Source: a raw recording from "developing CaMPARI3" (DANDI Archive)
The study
CaMPARI is a fluorescent calcium sensor that violet light converts permanently from green to red while calcium is high. Its fluorescence also dims reversibly on binding calcium. To develop CaMPARI3, candidate variants and CaMPARI1 were expressed in mice with viral vectors and compared by two-photon imaging of the living visual cortex.

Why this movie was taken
It is one of many recordings for comparing variants. Mouse phpV17-3 (P60) expresses CaMPARI1 variant 17 after retro-orbital injection of a PHP.N-capsid virus. It was imaged at 950 nm, 120 µm deep by the recording's name, during visual stimulation of unstored type and timing. Left: fluorescence (darker when calcium rises). Right: same area, dimming below each pixel's 85th percentile in the clip, in noise units, shown white. The clip covers 0 to 59.6 s, 0.4 s per frame (12 raw frames averaged), from late in a longer recording. It is a 172 x 172 px crop, enlarged 2-fold and smoothed. Crop and excerpt were chosen using the authors' traces, so are not a random sample. No motion or bleaching was corrected; noise, tissue movement, bleaching, stray light or vessel shadows can also show. Scale is not recorded; orientation may be rotated or mirrored.

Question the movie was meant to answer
Does the fluorescence of this variant change during the recording, and if so where, when and for how long?

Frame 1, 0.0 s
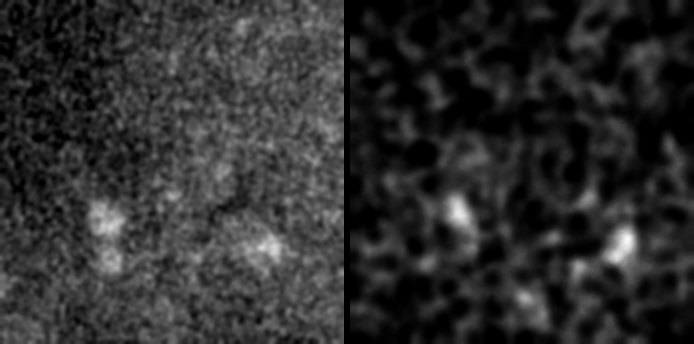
The tissue is the superficial visual cortex of a living mouse, around the layer 1/2 border or upper layer 2/3 if the 120 µm depth is right. Here neuronal cell bodies sit in a dense neuropil of dendrites and axons. When a neuron fires, voltage-gated channels admit calcium, which pumps and buffers then clear over a fraction of a second to seconds; repeated firing keeps it raised for longer. Calcium binding to the calmodulin-peptide switch of CaMPARI dims its unconverted green form, so activity should appear as a reversible loss of light. The recording asks whether variant 17 reports this in vivo.

A few compact bodies, probably somata, stand out from diffuse neuropil fluorescence: two adjoining ones and a brighter one beside a larger, fainter patch. Uneven virus uptake or expression could explain why so few are bright. The upper member of the pair and the brightest body lie furthest below their own bright reference level, by about 12 and 15%, consistent with raised calcium as the clip opens. The pair's lower member (7%) and the neuropil (4%) are low too, so part of the loss is shared. Network calcium could cause that part, but so could a different focal depth or more blood absorbing the light. Recovery in place, at different times in different cells, would favour calcium.

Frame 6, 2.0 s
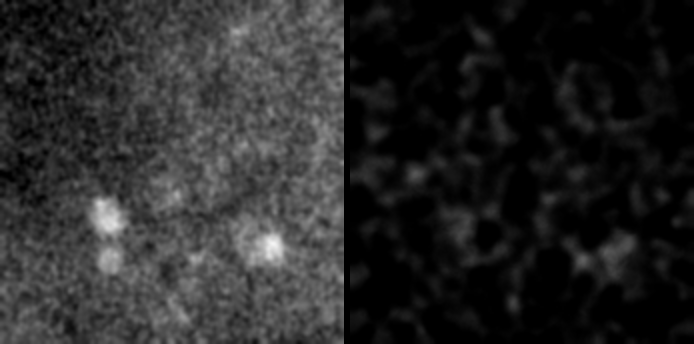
The two somata that opened the clip dimmed regain part of their fluorescence in place, as expected if calcium is falling and CaMPARI is returning to its brighter calcium-free state. Both begin to recover by about 0.8 s, and by 2.0 s each has won back roughly half of its loss: the pair's upper member goes from about 12% to 7% below its bright reference, the brightest body from about 15% to 7%. Neither is fully recovered. Extrusion and uptake after firing stops would probably produce a decline over about a second, slowed by calcium unbinding from the sensor.

The surrounding neuropil brightens too, from about 4% to 2% below its reference, so the recovery is not confined to these cells. Synaptic and dendritic calcium may be subsiding across the local network, but a slight focus change could also contribute: the pair's lower body loses a faint dark centre and the somata look more compact. The two cells recover together, so their timing does not separate calcium from a shared cause; repeated dimming in the same somata would be stronger evidence.

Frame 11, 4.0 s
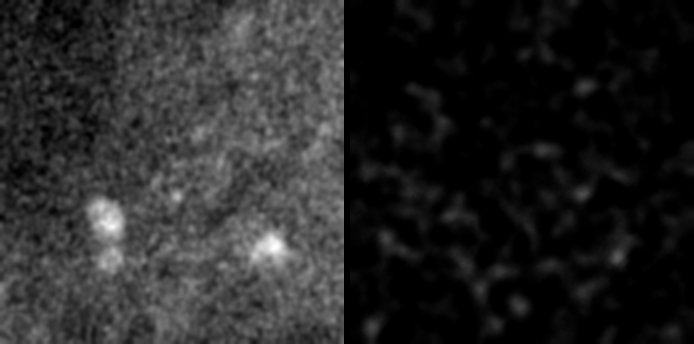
Recovery pauses in both candidate cells, so neither shows a clear new calcium rise. The pair's upper soma stays about 5 to 7% below its bright reference level from 2.0 to 4.0 s. The brightest body holds near 7% until 3.6 s and reaches 6% by 4.0 s, where only a small spot of dimming stands out. The two cells therefore follow much the same course, and most of the earlier loss is gone from both. Sparse continued firing, or slow clearance and unbinding from the sensor, could hold a calcium tail at this level.

A slow change in focal depth looks at least as likely. The brightest body broadens and merges with its fainter neighbour, the pair's upper soma widens and becomes mottled, and small bright points, perhaps processes, come and go in the nearby neuropil. Calcium changes a cell's brightness but not its outline. A faint neuropil dimming at 2.4 to 2.8 s fades without involving a recognisable cell, and I would not call it activity.

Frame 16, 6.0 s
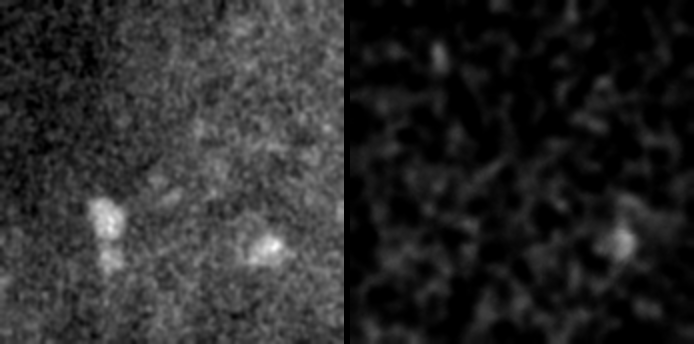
The brightest body dims again, possibly a second calcium rise in this neuron. It is about 3 to 4% below its bright reference level at 4.4 to 4.8 s, begins to dim at about 5.2 s and is 11% below by 6.0 s. Calcium entering over several bursts of spikes, faster than pumps clear it, could build up over this second and hold more CaMPARI in its dim, calcium-bound state. The pair's upper soma loses under 1% in the same time, while the lower one and the neuropil each lose about 2%. A shared loss is therefore present, but it is too small to explain the fall in the brightest body.

This is the repeat dimming I wanted, but it does not settle the matter. The loss is strongest on one side of the body, which flattens and becomes more elongated, while the bright points near the pair blur into a short streak. Those changes fit a shift in focal depth; the tissue moves too little sideways to cause the loss. The neuropil dimming could be diffuse synaptic activity, more blood absorbing light, or the same focus change. Whether the body recovers with its original outline should help separate these.

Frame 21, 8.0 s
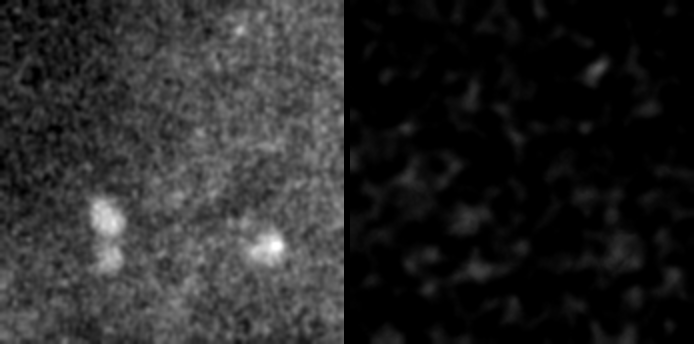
The brightest body regains its fluorescence, as expected if a calcium rise in this neuron is ending and CaMPARI is releasing calcium. Dimming stays strong through 7.2 s, weakens at 7.6 s and is almost gone by 8.0 s, so the episode lasted roughly 2.5 s from its onset near 5.2 s. A plateau followed by a faster fall could reflect firing that sustains calcium entry, then stops and lets pumps clear it. By 6.8 to 7.2 s the loss also covers the body more evenly, which slightly favours calcium.

The pair's upper soma dims weakly at about 6.8 to 7.6 s, starting later, so this could be modest separate firing.

Movement remains a serious rival. The body recovers with a broader, rounder outline, the streak near the pair vanishes, and a bright point appears in distant neuropil. The neuropil brightens over the same interval, so shared network activity or a returning focal plane could explain much of this.

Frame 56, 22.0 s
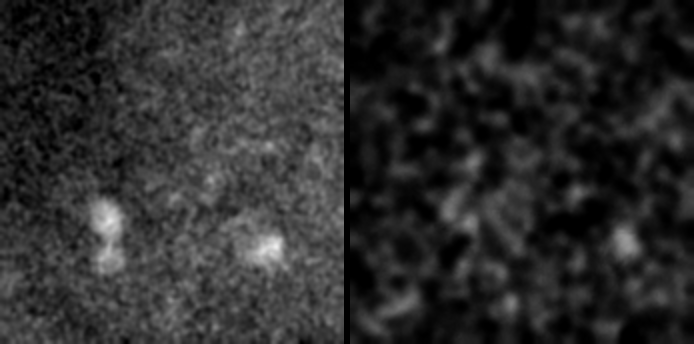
The brightest body passes through another dim phase and recovers, and this is now the best candidate for a neuron with recurring calcium rises. It begins to dim at about 11.2 s, stays 9 to 12% below its bright reference level from 12.0 to 16.8 s, and is near that level from 18.0 to 20.8 s. Through 15.2 s the paired somata lie only about 2 to 5% below theirs and the neuropil 2 to 3%, so a loss shared by the whole field explains only part of this phase. Renewed bursts of spikes, perhaps visually driven, could keep CaMPARI calcium-bound for these seconds, with pumps then restoring it; the stored file has no stimulus times to test this.

From about 20.8 s a different, shared dimming sets in. The neuropil loses about 4% in roughly a second, and by 22.0 s both the brightest body and the pair's upper soma have lost about 10%, the lower soma about 6%. Synaptic drive reaching many cells at once would fit this abrupt common onset, with spiking adding calcium in the two somata that lose most. Blood could also contribute: in other mice, gratings dim even calcium-insensitive GFP in this layer, because responding vessels obscure the light (PMC12119086). The body also looks broader and blockier, so a focus change is possible.

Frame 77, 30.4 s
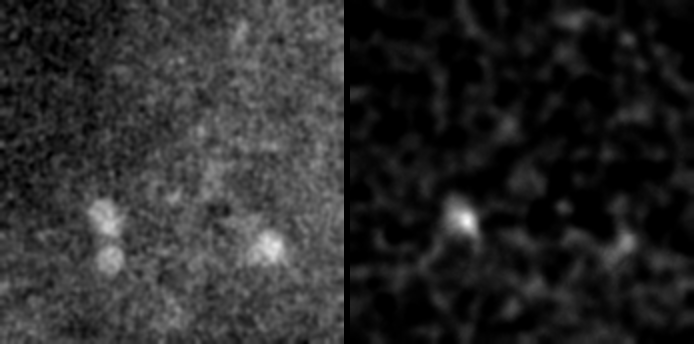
The pair's upper soma now becomes as strong a candidate for recurring calcium rises as the brightest body. Its loss deepens to about 12% by 23.2 to 23.6 s, eases to 6% by 25.6 s, dips slightly again at 26.4 s and is gone by 28.4 s. The brightest body is lowest at 22.4 s, at about 11%, and recovers sooner, to 4% by 25.6 s. Separate spike bursts could explain these unequal courses, with calcium entry putting more CaMPARI into its dim state and pumps reversing it over a few seconds.

At 28.4 s all three somata and nearly all the neuropil are near or above their bright reference together. The neuropil then starts to dim at about 28.8 s, some 8 s after the shared onset near 20.8 s, and by 30.4 s both candidate cells have fallen by about 12% and the lower soma by about 5%. The upper soma looks the more affected only because the brightest body started above its reference. A visual stimulus repeating at this interval could drive the local network each time. The upper soma is skewed and loses light mainly on one side, so a focus change remains a rival, as does light absorbed by responding vessels.

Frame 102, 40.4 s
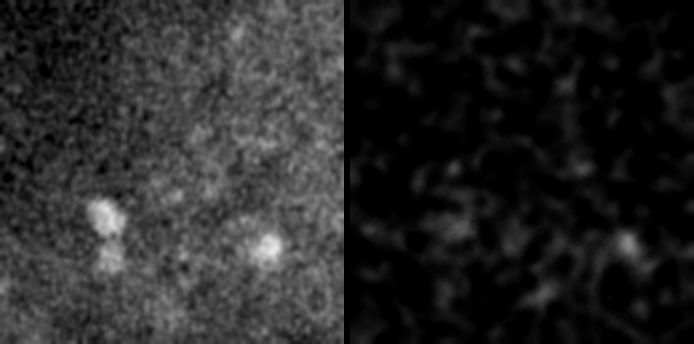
The pair's upper soma reaches its deepest dimming of this episode, about 13%, at 31.6 to 32.0 s, then recovers, as expected if a calcium rise peaks and pumps clear it. Recovery is half complete by about 33.4 s, but a loss of 4 to 5% lingers until 35.2 s, a tail that slow calcium unbinding from the sensor could lengthen. The brightest body is lowest near 31 s, at about 10%, and is back by 34.0 s. At 32.0 s the neuropil is within 2% of its bright reference, so the loss is concentrated in these two cells. That is better evidence for somatic calcium than at 30.4 s, and argues against a field-wide loss of light. Focus is still not excluded: the brightest body is broad and blurred at 32.0 s but compact and round by 35.2 s, while the pair's lower soma becomes less distinct.

From an unusually bright state at 36.4 s, a new shared dimming begins near 36.8 s, again about 8 s after the last. The neuropil loses about 4% by 37.6 s and both candidate cells 12 to 13% by 38.8 s, falls as large as the previous ones. The lower soma follows late, losing about 9% by 39.6 s. The brightest body recovers slightly and dims again by 40.4 s, perhaps with a second burst of spikes.

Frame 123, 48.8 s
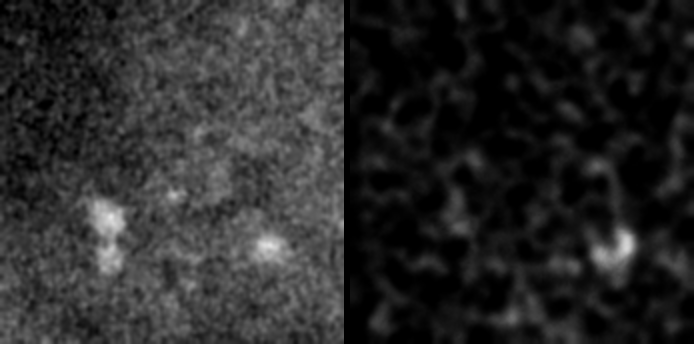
Both candidate cells enter another dim phase, possibly a new calcium rise, after several seconds probably near resting calcium. First the second dip in the brightest body ends: it is deepest near 40.8 s, at 9%, and gone by 42.4 s, and by 43.2 to 44.8 s all three somata and nearly all the neuropil are near or above their bright reference. From about 44.8 s, some 8 s after the last shared onset, the neuropil dims, and the two cells follow within about a second. By 46.8 s the brightest body has lost about 12% and the pair's upper soma about 9%. The brightest body recovers a little at 47.6 s, then reaches 12% below its reference at 48.8 s, with the upper soma 8% below. Two bursts of spike-driven calcium entry could produce these two dips; the neuropil dims twice as well, so part of each is shared.

The loss in the brightest body forms a crescent around a persisting bright centre, and the body flattens, as it did near 6.0 s. That recurring shape keeps a repeated focus shift in play. The regular spacing would suit a repeating stimulus, acting through calcium or through vessels that absorb light.

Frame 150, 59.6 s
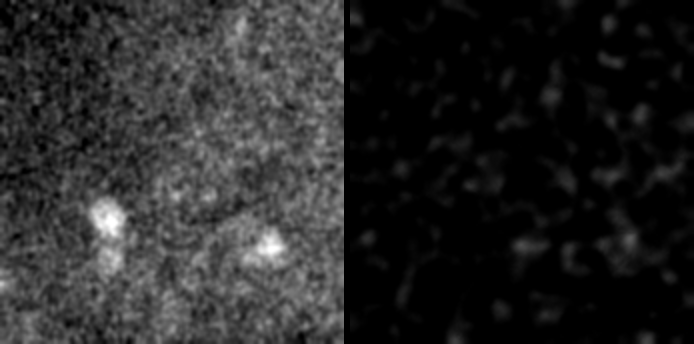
Both candidate cells regain their fluorescence by about 50.8 s, so any calcium rise at 48.8 s has ended, with CaMPARI back in its brighter calcium-free state. At 52.4 s all three somata and nearly all the neuropil are at or above their bright reference.

A further shared dimming begins near 52.8 s, and this time the pair's upper soma responds more strongly. It falls from 4% above its reference to about 9% below at 54.4 s, while the brightest body falls by about 9%. The upper soma recovers by 57.6 to 58.0 s. The brightest body stays near 7% below until 57 s, is only half recovered at 58.0 s and is 6% low again at 59.6 s, when the upper soma is bright. Different firing in the two cells could explain this, since a single shared cause should not favour a different cell each time.

Variant 17's fluorescence therefore does change reversibly, mainly in these two somata, for a few seconds at a time. Shared onsets near 20.8, 28.8, 36.8, 44.8 and 52.8 s are 8 s apart, which points to a repeating visual stimulus. The losses confined to particular cells, at 12 to 16 s and 32.0 s, are the best evidence for calcium; without stimulus times or a calcium-insensitive control it remains unproven.

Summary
Neuronal firing opens calcium channels, and calcium binding dims CaMPARI's unconverted green form. Pumps and buffers then lower calcium and restore the fluorescence. Against diffuse neuropil, three probable somata stand out, and two dim and recover in place, losing up to about 15% of their recorded brightness.

The brightest body opens the clip dim, then dims in repeated episodes at about 5–8, 11.5–17, 21–25, 29–33, 37–42, 45–50 and 53–58 s. The pair's upper soma dims strongly at 0, 21–27, 29–35, 37–42, 45–50 and 53–57 s, but little between 12 and 15 s. The lower soma loses a few per cent each time, about what its share of a field-wide loss would predict. The neuropil dims by 3–4%, and from 20.8 s its onsets come every 8 s (20.8, 28.8, 36.8, 44.8, 52.8 s). On average the upper soma loses nearly twice, and the brightest body more than twice, what that shared loss would predict. Extra calcium in these two cells, on top of a shared response to a repeating stimulus, would explain this. Sideways tissue movement is too small to; a focus change or light absorbed by blood could contribute.

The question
The movie answers this largely. Fluorescence does change, reversibly, mainly in the brightest body and the pair's upper soma. Most episodes last about 2–5 s, some with a partial recovery midway. The contrast between 0.0 s (both dim) and 4.0 s (both partly recovered) shows the change, as do the falls of about 12% in both cells after 28.4, 36.4 and, somewhat less in the upper soma, 44.8 s.

Whether calcium is the cause is not settled. Loss concentrated in the brightest body at 12–16 s and in the upper soma at 32.0 s supports it; shared neuropil dimming and changing outlines at 6.0 and 48.8 s weaken it. Without stimulus times, a calcium-insensitive control or a matched comparison with another variant, the movie cannot show how well variant 17 performs.

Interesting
1. The dimming is probably paced by the visual stimulus. Counted from the start of each recording, the field dims at nearly the same point of an 8 s cycle, about 4 s in, in this recording and another from the same mouse. It does so in two from a second mouse too; the cycle is weaker in single recordings of variants 15 and 8. Spontaneous vessel oscillations would not keep step between animals. A related CaMPARI study alternated 4 s drifting gratings with 4 s of grey (PMC9871923), which would fit. I am fairly confident of the pacing, but the protocol used here is inferred. Aligning traces to logged stimulus times would test it.

2. What dims the neuropil is open. Synaptic and dendritic calcium could, but drifting gratings also dim calcium-insensitive GFP in mouse visual cortex, because responding vessels obscure the light (PMC12119086). The neuropil is often half-way down within about 0.5 s of the expected onset, which seems fast for vessels, but the smoothing blurs such timing. My confidence is low. A calcium-insensitive fluorophore and labelled vessels would separate these.

3. The two responsive somata differ from episode to episode: the brightest body dominates at 12–16 s, the upper soma at 32.0 and 54.4 s. Neurons tuned to different stimuli, such as different directions of motion, could do this. The lower soma adds little of its own; it could be silent, tuned to other stimuli, saturated with calcium, or not a neuron. My confidence is low to moderate. Sorting responses by stimulus, with motion-corrected volume imaging, would help.

